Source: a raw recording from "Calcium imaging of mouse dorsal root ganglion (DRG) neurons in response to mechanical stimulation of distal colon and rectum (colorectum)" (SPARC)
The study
The authors image whole ex vivo DRGs still connected to the colorectum while it is stimulated mechanically (distension, mucosal shear) or chemically, to characterise colorectal afferents and locate them among the ganglia. VGLUT2 sensory neurons express GCaMP6f (brighter when calcium rises).

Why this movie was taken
It is one of many recordings across animals, spinal levels and stimuli, not chosen for what it shows. L1 ganglion, female, 19.7 weeks, zymosan group (treatment not explained). From the file name, the stimulus is fluid flow along the colorectal lining; onset times are not recorded. "Lyr1" probably means a focal layer (unsure). Only a small share of a ganglion's neurons serve the colon. Widefield. Top: fluorescence as deposited, reduced. Bottom: same field, aligned, each spot's rise over its baseline relative to its surroundings (black none, white 4%), lightly smoothed in space and time; field-wide changes are hidden, and movement, focus shifts or debris can light it up. Rings or crescents there during tissue shifts are probably dust. 175 frames, stated as 0 to 34.8 s, one kept in 12, so brief events can be missed; the record's frame rate does not fit the file. Scale unknown.

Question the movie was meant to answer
Do any neurons in this ganglion change calcium during colorectal mucosal shear, and if so where and when?

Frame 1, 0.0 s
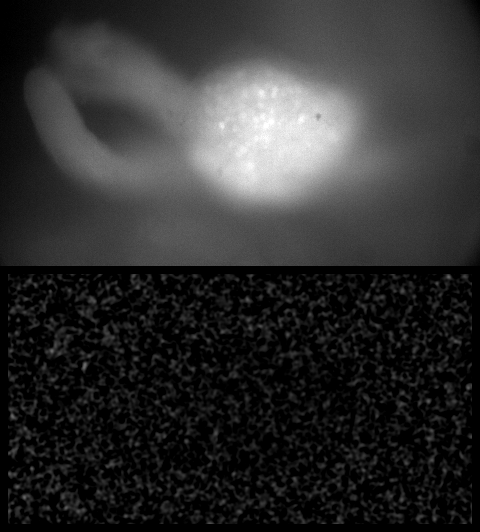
Sensory neurons whose cell bodies are packed into this L1 ganglion link the colorectum to the spinal cord. Each has an axon that splits, with one branch running to a peripheral target and the other into the cord. When flow shears the colorectal lining, it may deform afferent endings, or act on them through epithelial cells, and open mechanosensitive channels. Spikes then travel up the axon, and in DRG neurons generally, those that invade the cell body open voltage-gated calcium channels. GCaMP6f reports the calcium entering there, usually rising within a fraction of a second and fading more slowly, so a responding neuron should light up as a discrete, soma-sized spot. Few should do so, since most L1 neurons serve skin, muscle or other organs.

For now the ganglion appears quiet. Its VGLUT2 neurons glow at rest, with some somata standing out in its upper and central parts over haze from cells out of focus. Those brighter cells may simply express more sensor, sit nearer focus or hold more resting calcium. Two paler cords join one end, probably root or nerve bundles of axons. The change map shows only fine speckle, also outside the tissue, with no distinct soma-shaped rise within the ganglion. Whether shear has begun is unknown.

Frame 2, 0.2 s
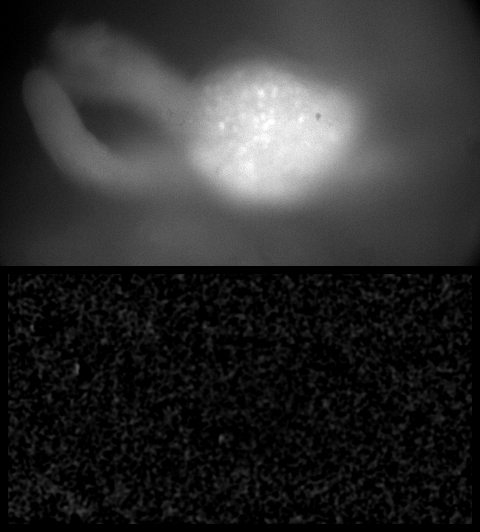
The ganglion's neurons remain quiet: none shows a convincing calcium rise over this interval. The same somata stand out at rest, and the change map has no new compact, soma-sized signal inside the ganglion that exceeds the flicker. A faint mark at its lower margin coincides with a small dark speck rather than a bright cell body, and two others lie along the curved cord and near its end, which has shifted slightly. These fit small tissue movement or dust better than spiking neurons.

The movement could come from bath flow or from tension passed along the attached nerves, so it does not show that shear has begun. If it has, any colorectal afferents in this layer have not yet fired enough to raise somatic calcium detectably. Two tenths of a second is also little time for GCaMP6f to build up, and weak or deeper responses could be lost in haze.

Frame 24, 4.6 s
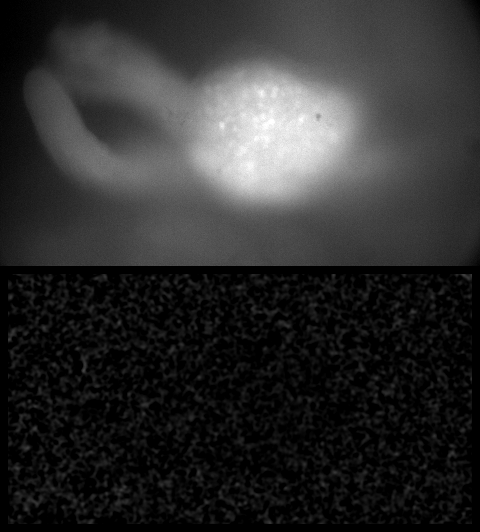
The VGLUT2 neurons in the focal layer stay at resting calcium through these four seconds. The same somata stand out in the upper and central ganglion, and no compact, soma-sized rise builds or persists there above the flicker. The mark at the lower margin has gone, which supports reading it as movement or dust. A faint streak beside the curved cord follows its edge, and the cord's free end has shifted slightly, so displacement of the nerve or root explains it better than calcium in axons.

This silence says more than the earlier one, because GCaMP6f has now had ample time to report a sustained burst in a focused soma. Either shear has not started, or no colorectal afferent in this layer is firing strongly enough to load its cell body with calcium. One or two spikes, a brief transient between sampled frames, or a responder deeper in the ganglion could still be missed.

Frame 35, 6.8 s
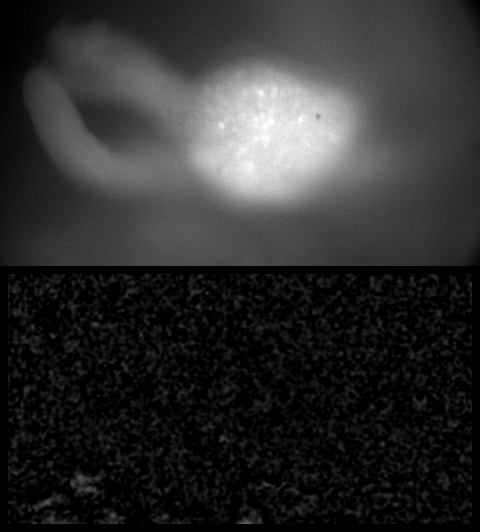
The ganglion's neurons still hold resting calcium, but the tissue around them seems to be starting to move. From about 6.0 s, diffuse patches build in the change map below the curved cord and then below the ganglion, all outside the mass of cell bodies. They lie over dim, structureless background, are broader and more ragged than a soma, and strengthen together over about 0.8 s. Displacement of out-of-focus tissue or drifting material explains this better than sensory neurons firing. The somata also look slightly less crisp, which suggests a small focus change.

Inside the ganglion, a faint spot near its lower margin lies close to the dark speck seen earlier, so it is weak evidence for a responding neuron. The movement could be the first mechanical sign of flow reaching the preparation, but that is a guess. If shear has begun, no afferent in this layer is yet firing enough to load its soma detectably.

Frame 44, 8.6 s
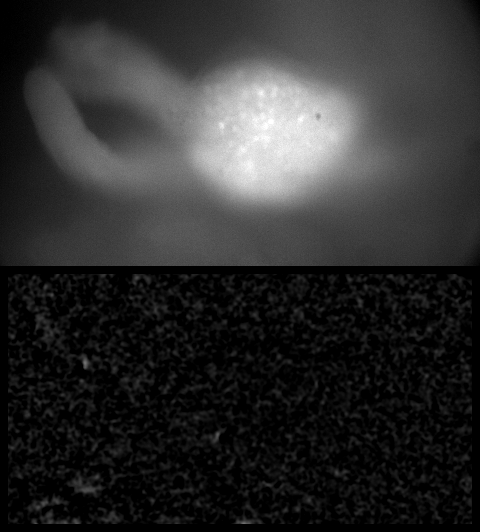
The ganglion's neurons still hold resting calcium, while the tissue around them appears to drift and partly return. The diffuse patches outside the ganglion strengthen until about 8.0 s, then weaken by 8.6 s. As they fade, a faint haze appears at the curved cord's free end, which has shifted slightly. This looks more like slow displacement of out-of-focus tissue than the start of a sustained change.

A small elongated mark between the two cords appears at 7.2 to 7.4 s, is lost by 8.0 s and returns by 8.6 s. No focused cell bodies are visible there, so a moving edge or debris is likelier than a firing neuron. The faint streak at the ganglion's lower margin again lies by the dark speck, which makes movement the better explanation.

No soma brightens and then decays as GCaMP6f would after a burst. If the drift reflects flow starting, which remains a guess, it has not detectably recruited afferents in this layer.

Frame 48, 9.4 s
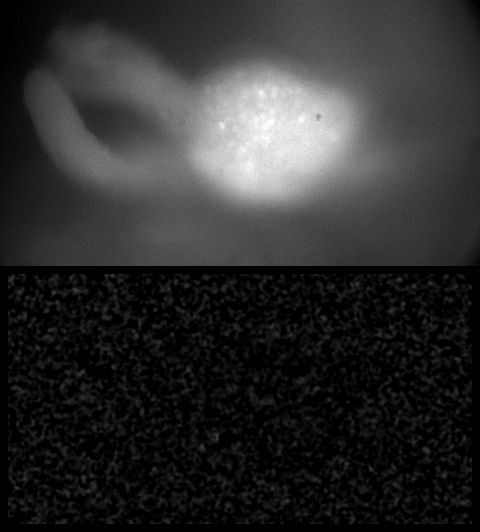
The tissue appears to settle back while the ganglion's neurons stay at resting calcium. The patches outside the ganglion fade almost completely by about 9.0 s. The haze at the curved cord's free end peaks around 8.8 to 9.0 s and is gone by 9.2 s, and the mark between the cords is lost by 9.0 s. Separate places clearing within about half a second fits one mechanical disturbance relaxing better than independent bursts of firing. Only the streak beside the lower-margin speck lingers, weakening.

The settling also makes a hidden response less likely: a soma strongly loaded with calcium during the movement could still be fading now, yet none stands out in this layer. A faint broad patch over the central bright somata at 9.4 s barely exceeds the flicker and has no clear cell outline, so it is not yet a response. What caused the roughly three-second disturbance, whether flow or handling, remains unknown.

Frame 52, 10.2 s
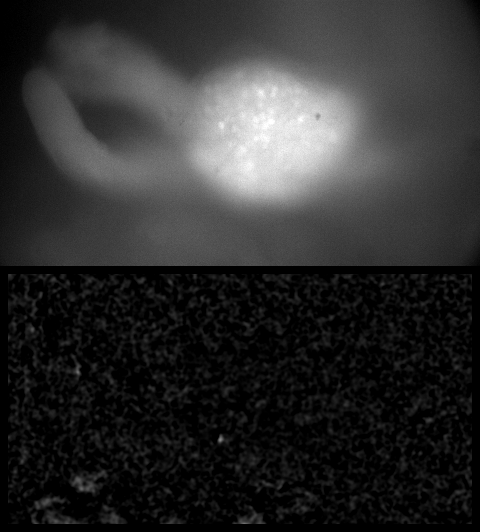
The ganglion's neurons remain at resting calcium while a second mechanical disturbance begins. At about 9.8 s the diffuse patches below the curved cord return where they appeared before, and by 10.0 s they have strengthened and spread below the ganglion. The mark on the curved cord's inner edge returns with them, and the cord's free end shifts slightly outward. Such repetition in the same order and places suggests tissue being displaced again, perhaps by pulsed flow or by gut contractions pulling on attached nerves, though two episodes cannot establish a rhythm.

A compact spot appears near the ganglion's lower margin by 10.0 s and holds at 10.2 s. Its abrupt, small rise could resemble a firing soma, but it sits at the dark speck and again accompanies the movement, so a shifting speck is likelier. The faint central patch at 9.4 s has not grown or persisted, so it was probably flicker.

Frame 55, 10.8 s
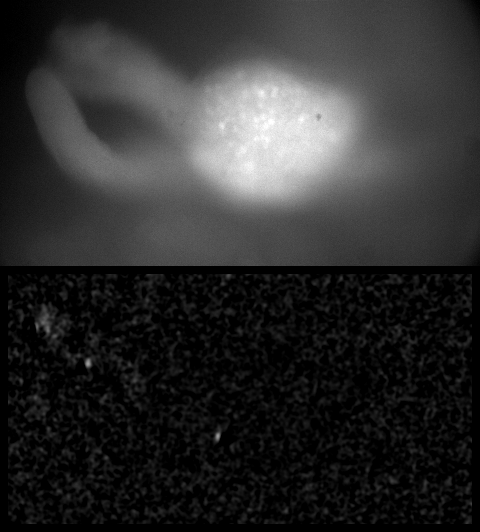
The ganglion's neurons remain at resting calcium while the tissue swings back. The patches outside the ganglion persist to 10.4 s and are gone by 10.6 s. By 10.8 s a haze covers the curved cord's free end, which has moved inward more than the ganglion has. The first disturbance also ran from patches to haze at the cord's end, but this one is faster, which favours an attached nerve or root rocking back and forth. Pulsed flow or gut contraction remains a guess as the driver.

The spot between the cords grows from 10.6 to 10.8 s, but no focused somata lie there. The spot at the ganglion's lower margin is lost by 10.6 s, then returns slightly displaced and elongated. A firing soma would brighten in place and decay, so this strengthens the reading of a shifting speck. No focused cell body shows a convincing rise, so the swinging has not detectably recruited afferents in this layer.

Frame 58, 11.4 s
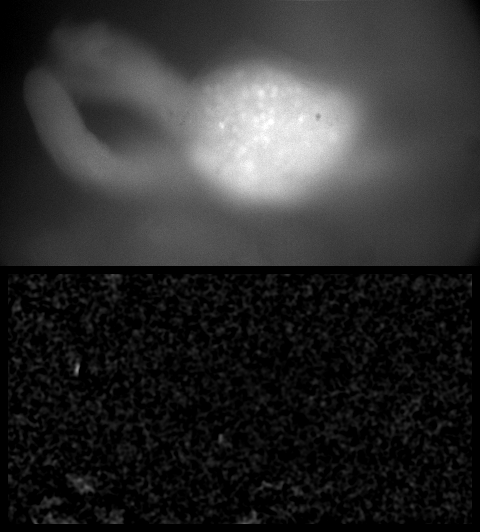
The ganglion's neurons stay at resting calcium as the attached cord swings outward again, starting a third displacement. The haze at the curved cord's free end holds to 11.0 s, fades by 11.2 s and is gone by 11.4 s, when that end lies farther out. Diffuse patches below the cord and ganglion return from 11.2 s. This opposite timing supports a rocking nerve or root, but the outward phases began near 6.0, 9.8 and 11.2 s, so the rhythm is uneven. Irregular gut contractions or unsteady flow could pull this way; neither can be confirmed.

The signal between the cords shifts to the curved cord's inner edge, as a moving edge would. The ganglion's lower-margin spot drops sharply by 11.2 s and is weakly back by 11.4 s on the opposite side of the faint dark speck there. That speck shifts with the cord's swings, farther than the ganglion does, so it brightens one border and then the other as it moves. A soma clearing calcium would instead fade in place.

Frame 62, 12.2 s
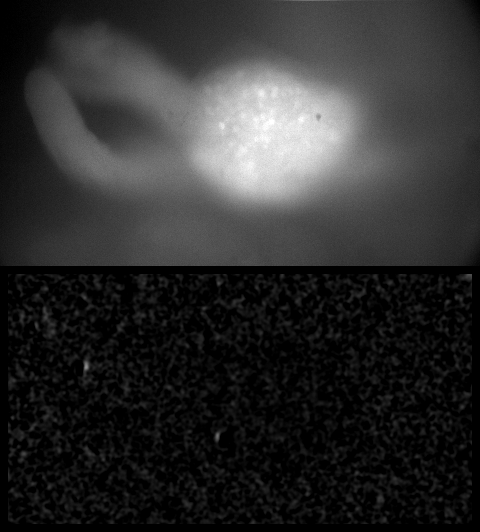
The ganglion's neurons stay at resting calcium while the attached cord completes a third swing and starts back inward. The diffuse patches outside the ganglion hold to 11.6 s, weaken by 11.8 s and are gone by 12.0 s. By 12.2 s the cord's free end lies slightly farther in, with a trace of haze barely above the flicker. This repeats the earlier order of patches, then haze, so a rocking nerve or root remains the best reading, its driver still unknown.

The marks at the curved cord's inner edge and the ganglion's lower margin both nearly vanish at 12.0 s, then return at 12.2 s in displaced positions. That fits the tissue passing through its reference position, not two structures filling with calcium. The lower-margin mark is now a thin crescent bordering a dark patch, so dust is likelier than a firing soma. Nothing yet shows that this motion recruits colorectal afferents in this layer.

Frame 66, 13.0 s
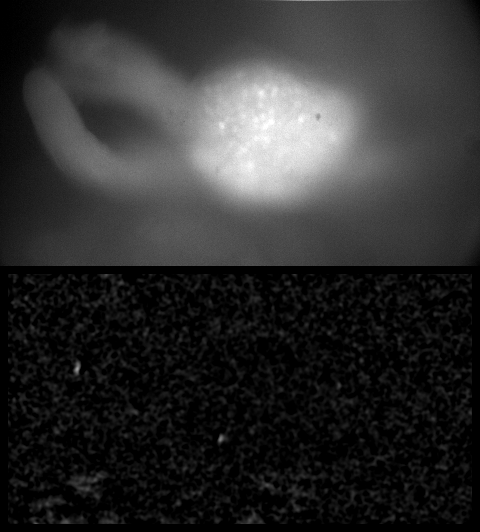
The ganglion's neurons stay at resting calcium while the attached cord completes its inward swing and starts a fourth outward one. A weak haze holds at the cord's free end to 12.6 s and is gone by 12.8 s. The patches outside the ganglion then return and strengthen by 13.0 s, with the cord's end farther out. The last three outward phases began about 1.4 and 1.6 s apart, so the motion now looks more regular than I described earlier. If the stated times hold, that is fast for mouse colonic contractions, which tilts my guess toward pulsed flow or a pump.

The lower-margin crescent fades by 12.8 s and reappears at 13.0 s as a compact, displaced spot, while the mark by the cord's inner edge shifts the opposite way. Such jumps tied to swing direction fit dust and a moving tissue edge, not calcium in a fixed soma. No focused cell body shows a distinct rise, so repeated displacement alone is not visibly exciting neurons in this layer.

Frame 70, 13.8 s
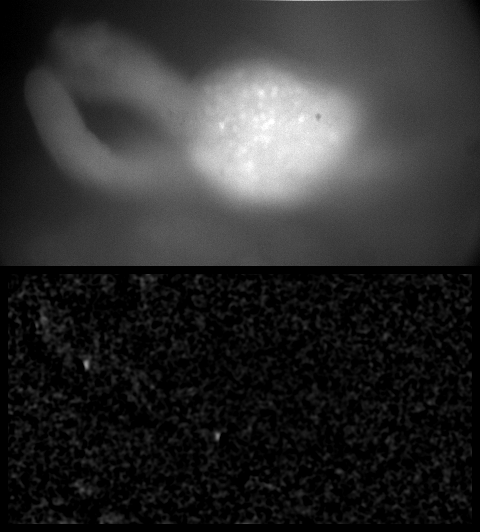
The ganglion's neurons stay at resting calcium while the attached cord swings back inward for a fourth time. The patches outside the ganglion persist to 13.4 s, weaken by 13.6 s and are faint at 13.8 s, when the cord's free end lies slightly farther in and a weak haze spreads along it. Patches and haze overlap here instead of following one another cleanly, so the cord and the deeper background probably move partly independently rather than as one rigid piece.

The marks at the cord's inner edge and the ganglion's lower margin again nearly vanish together at 13.6 s, then reappear displaced at 13.8 s. Two distant cells would be unlikely to lose and regain calcium so fast and in step, so shared movement remains the better explanation. No focused soma rises and decays, and repeated swings have left no accumulating calcium signal in this layer. Weak firing, or responders outside focus, remain possible.

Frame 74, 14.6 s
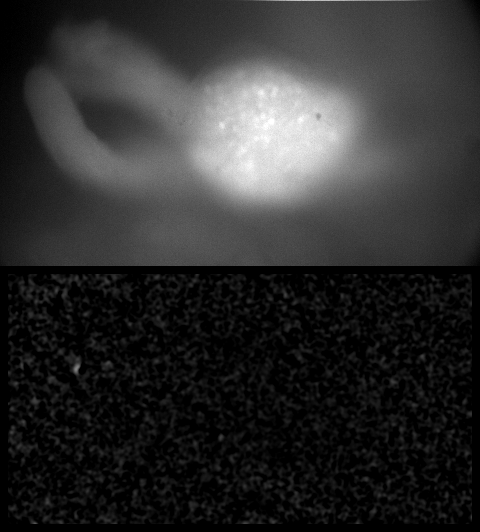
The ganglion's neurons stay at resting calcium while the attached cord finishes its inward swing and turns outward a fifth time. The haze at the cord's free end peaks at 14.0 to 14.2 s, alongside a weaker patch in the gap between the cords, where no focused somata lie. Both fade by 14.4 s and are gone at 14.6 s, when the cord's end has come most of the way back toward its starting position. This turn comes about 1.6 s after the last, supporting a fairly regular driver such as pulsed flow, though the stated times are uncertain.

The lower-margin mark holds to 14.2 s and vanishes by 14.4 s, while the one at the cord's inner edge reappears displaced outward, again tracking movement. Around 14.4 s the somata and the small specks near the cord junction briefly sharpen together, so the tissue probably rocks slightly in depth too. Such focus changes could mask weak responses, but no focused soma shows a sustained calcium rise.

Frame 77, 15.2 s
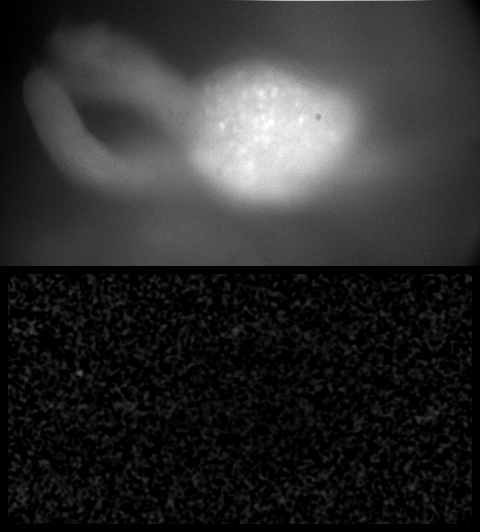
The ganglion's neurons stay at resting calcium as the rocking gives way to a lasting shift of the tissue. Between 14.8 and 15.4 s the ganglion and both cords move together in one direction and hold there, the cord's free end travelling about six times as far as the ganglion. Such graded travel means the tissue pivots as one attached piece, as it might if tension on the nerve or root changed. The patches below the cord and ganglion, which accompanied each earlier outward phase, do not return. The load that drove the rocking therefore seems to have stopped or changed, which interrupts the rhythm I ascribed to pulsed flow without ruling that driver out.

The mark at the cord's inner edge shrinks from a crescent to a small spot by 15.0 s, as a tissue edge moving to a new position would. The lower-margin mark stays absent, so nothing there behaves like a loaded soma slowly clearing calcium. This shift evokes no distinct rise in any focused cell body. A faint patch at the ganglion's upper edge at 15.2 s does not exceed flicker.

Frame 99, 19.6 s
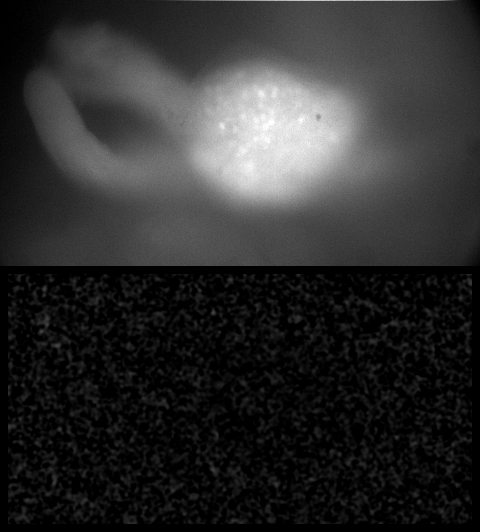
One neuron in the central ganglion probably shows a brief, weak calcium transient, while the tissue lies quiet in its new position. A soma-sized spot appears around 17.8 s, peaks at 18.0 to 18.2 s at between 1 and 2% above rest and is gone by about 18.8 s. It stands clear of fluctuations elsewhere in the ganglion, keeps its place and coincides with no swing, so movement is a poor explanation. The same spot brightens once, for about a second, in a shear recording from another focal layer of this ganglion, which also favours a real cell. The time course suits one or a few spikes, as GCaMP6f in DRG somata falls back within 1 to 2 s (PMC6513768). Overlying haze may dilute the signal. Whether shear evoked it cannot be told.

The rocking does not resume. The patches below the cord and ganglion stay away, and the mark at the curved cord's inner edge fades by about 17.4 s and is gone by 18.2 s. The swings therefore look like a bout lasting several seconds. In another L1 shear recording of this dataset the ganglion rocks every 1.5 s for about 20 s, so pulsed flow remains a fair guess even though this bout stopped early. The other somata stand out unchanged.

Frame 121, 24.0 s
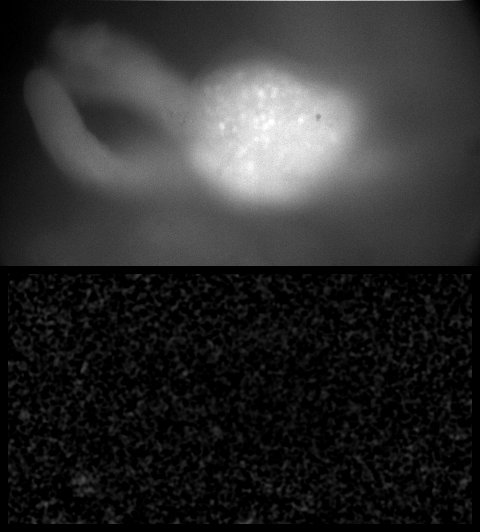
The ganglion's neurons stay at resting calcium through another four seconds, while the background beyond it is displaced again and this time held. The same somata stand out in the upper and central ganglion, slightly crisper than at 19.6 s, and none brightens and fades as GCaMP6f would after a burst. The patch below the curved cord rebuilds smoothly from about 22.2 s, levels off by 23.4 s at a little under half its strength at 8 s, and is still there at 24.0 s. The cord's free end does not swing with it. A slow, held displacement fits a sustained load better than renewed rocking. In a distension recording of this ganglion the same patches brighten in four growing steps, so a load from the colorectum is a reasonable guess.

If flow or pressure is acting on the gut now, it is not making any afferent in this focal layer fire in sustained fashion. Neurons outside this plane, or too few spikes to raise somatic calcium detectably, remain possible.

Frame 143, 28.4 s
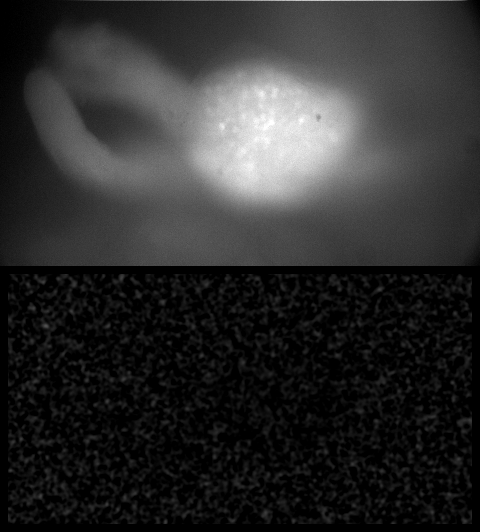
The ganglion's neurons show no clear calcium response for another four seconds, while the held displacement of the background ends. The faint patch below the curved cord stays level until about 27.2 s, then drops away within about half a second, and the ganglion makes a tiny shift at the same moment. No haze follows at the cord's free end. A steady hold of about four seconds with an abrupt end looks like a load being released rather than gradual settling, though what applied it is not recorded.

The same somata stand out in the upper and central ganglion. One site in the upper central ganglion averages a few tenths of a percent above rest from about 26.6 to 28.2 s, at the limit of what can be told from noise, so it is at most a hint of a spike or two. No afferent in a focused soma has fired strongly either under the held load or just after its release; sparse spikes, deeper responders or absent shear remain possible.

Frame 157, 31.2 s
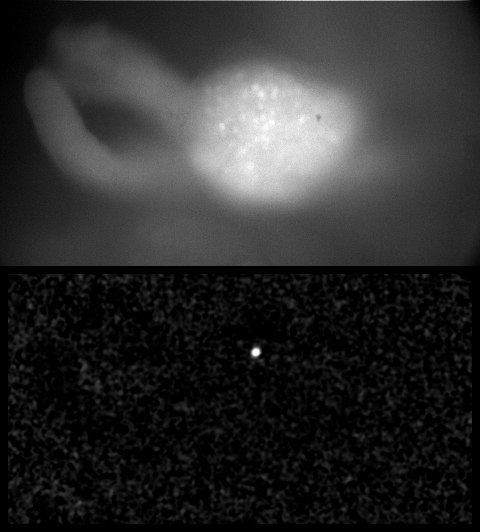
One sensory neuron in the upper central ganglion now loads its cell body with calcium, the first strong and lasting response in this recording. A faint spot at 29.8 s strengthens in place through 30.2 s and exceeds the map's range by 30.8 s, still doing so at 31.2 s. The matching soma stands out in the fluorescence itself, about 4% brighter relative to its surroundings. A climb over roughly a second suggests a train of spikes, each adding calcium before the last is cleared: in this kind of preparation GCaMP6f signals begin to sum above about one spike every two seconds (PMC6513768). Smoothing blurs the onset in the map.

Slight movement marks at the cord's inner edge and the ganglion's lower margin precede it, around 28.8 to 29.2 s. Neighbouring somata do not rise, however, the ganglion's overall sharpness does not change with the rise, and the larger swings never lit this cell, so movement or refocusing is a poor explanation.

A single strong responder fits sparse colorectal innervation. The rise starts about two and a half seconds after the background's held displacement ended, so if that displacement marked the stimulus, this is a late or after-response. Spontaneous firing remains possible without an onset time.

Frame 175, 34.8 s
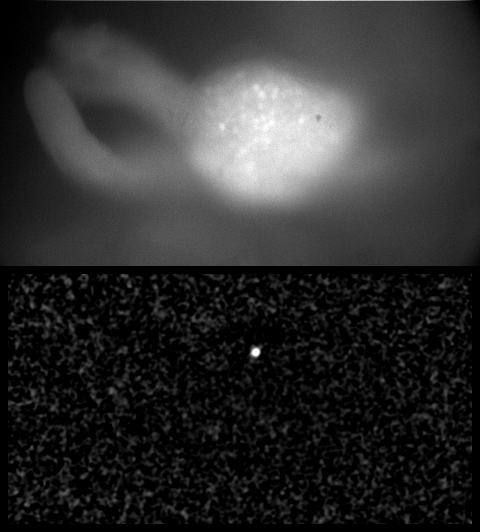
The same upper-central sensory neuron keeps its calcium raised until the recording ends, and no other soma joins it convincingly. Its spot stays fixed and above the map's range, and in the fluorescence the cell holds at 4 to 5% above rest from 31.2 to 34.8 s without declining. In DRG somata GCaMP6f usually returns to baseline within 1 to 2 s of a spike (PMC6513768), so four seconds without decay points to continued firing rather than slow clearance after one burst.

A weak haze in the gap between the cords is clearest at 32.4 to 33.0 s and nearly gone by 34.2 s. It coincides with a temporary dimming of the whole field, strongest outside the ganglion, so uneven light loss explains it better than activity in axons. The neuron's signal does not follow it, which strengthens the case for real calcium entry.

This layer therefore contains one strong, late responder among many quiet neurons. Sustained firing would suit a slowly adapting colorectal afferent, but without a stimulus time or a visible recovery, linking it to shear remains a guess, as does any effect of zymosan.

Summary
Sensory neurons in this L1 ganglion link peripheral organs to the spinal cord. Shear can open mechanosensitive channels in colorectal endings. Spikes that invade the cell body then admit calcium, which GCaMP6f reports.

For most of the movie the neurons in the focal layer stayed at resting calcium. The attached cord, probably a nerve or root, and the background moved from about 6 s. Outward phases began near 6.0, 9.8, 11.2, 12.8 and 14.4 s, and the rocking ended at about 15 s with a lasting shift of the whole tissue. A weaker background displacement then built from about 22 s and was released at about 27.2 s. No soma responded convincingly during the rocking. In a distension recording of this ganglion the same background patches brighten in four growing steps, and another L1 shear recording rocks every 1.5 s from about 6 to 27 s. The movement here therefore probably reflects load on the colorectum, but that is not proved.

One central neuron probably gave a weak transient, 1 to 2%, at about 18 s. At about 29.8 s one upper-central neuron began to load with calcium, reached about 4% by 30.8 s and held 4 to 5% to the end. Continued spiking is the likeliest cause, because GCaMP6f in DRG somata usually recovers within 1 to 2 s (PMC6513768). Distension steps in the sister recording last 4 to 5 s on the stated clock, close to the 5 s published for this preparation (PMC6513768), so the times are probably roughly right.

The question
Yes, one neuron clearly changes calcium and a second probably does, but the movie cannot tie either to shear. The clear responder lies in the upper central ganglion. Its rise starts near 29.8 s, is unmistakable at 30.8 to 31.2 s and persists at 34.8 s. Frames at 0.0, 9.4, 12.2 and 19.6 s show no such spot, including during the tissue swings. Its fixed, soma-sized shape, matched by a newly bright cell in the fluorescence, argues against movement or dust. The same site also brightens, blurred, from about 30.5 s in a shear recording of another focal layer, after weaker rises near 18, 24 and 27 s, and shows no clear rise during the distension steps. The weaker candidate, in the central ganglion, peaks at 18.0 to 18.2 s and fades within about a second. Without an onset time, spontaneous firing or input from another organ remains possible. Brief, weak or deeper responses may have been missed.

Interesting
1. The responder was inconspicuous at rest beside brighter somata. Resting brightness may therefore reflect sensor level or focus more than excitability. I am fairly sure of the observation, less of its meaning. Colorectal retrograde tracing with a second, calcium-independent label would test whether this is a colonic afferent with low resting calcium.

2. The strong response came late: about 15 s after the last outward swing began, and about 2.5 s after the held displacement was released. If that release marks the end of flow, the cell may fire to the end of shear, or with delay; a similar time in a second shear recording makes pure chance less likely but does not exclude ongoing activity. The timing is fairly sure; its link to the stimulus is a guess. Recording gut pressure, flow and nerve spikes with imaging, over repeated trials and without flow, would test it.

3. No neighbour clearly joined the active neuron within about four seconds. In mice, colonic inflammation increases gap-junction coupling among satellite glia and is thought to raise neuronal excitability (PMC4602093); no spread is evident here, but one cell and a short window prove little. Stimulating single neurons in zymosan and control ganglia, with and without gap-junction blockers, would test spread.

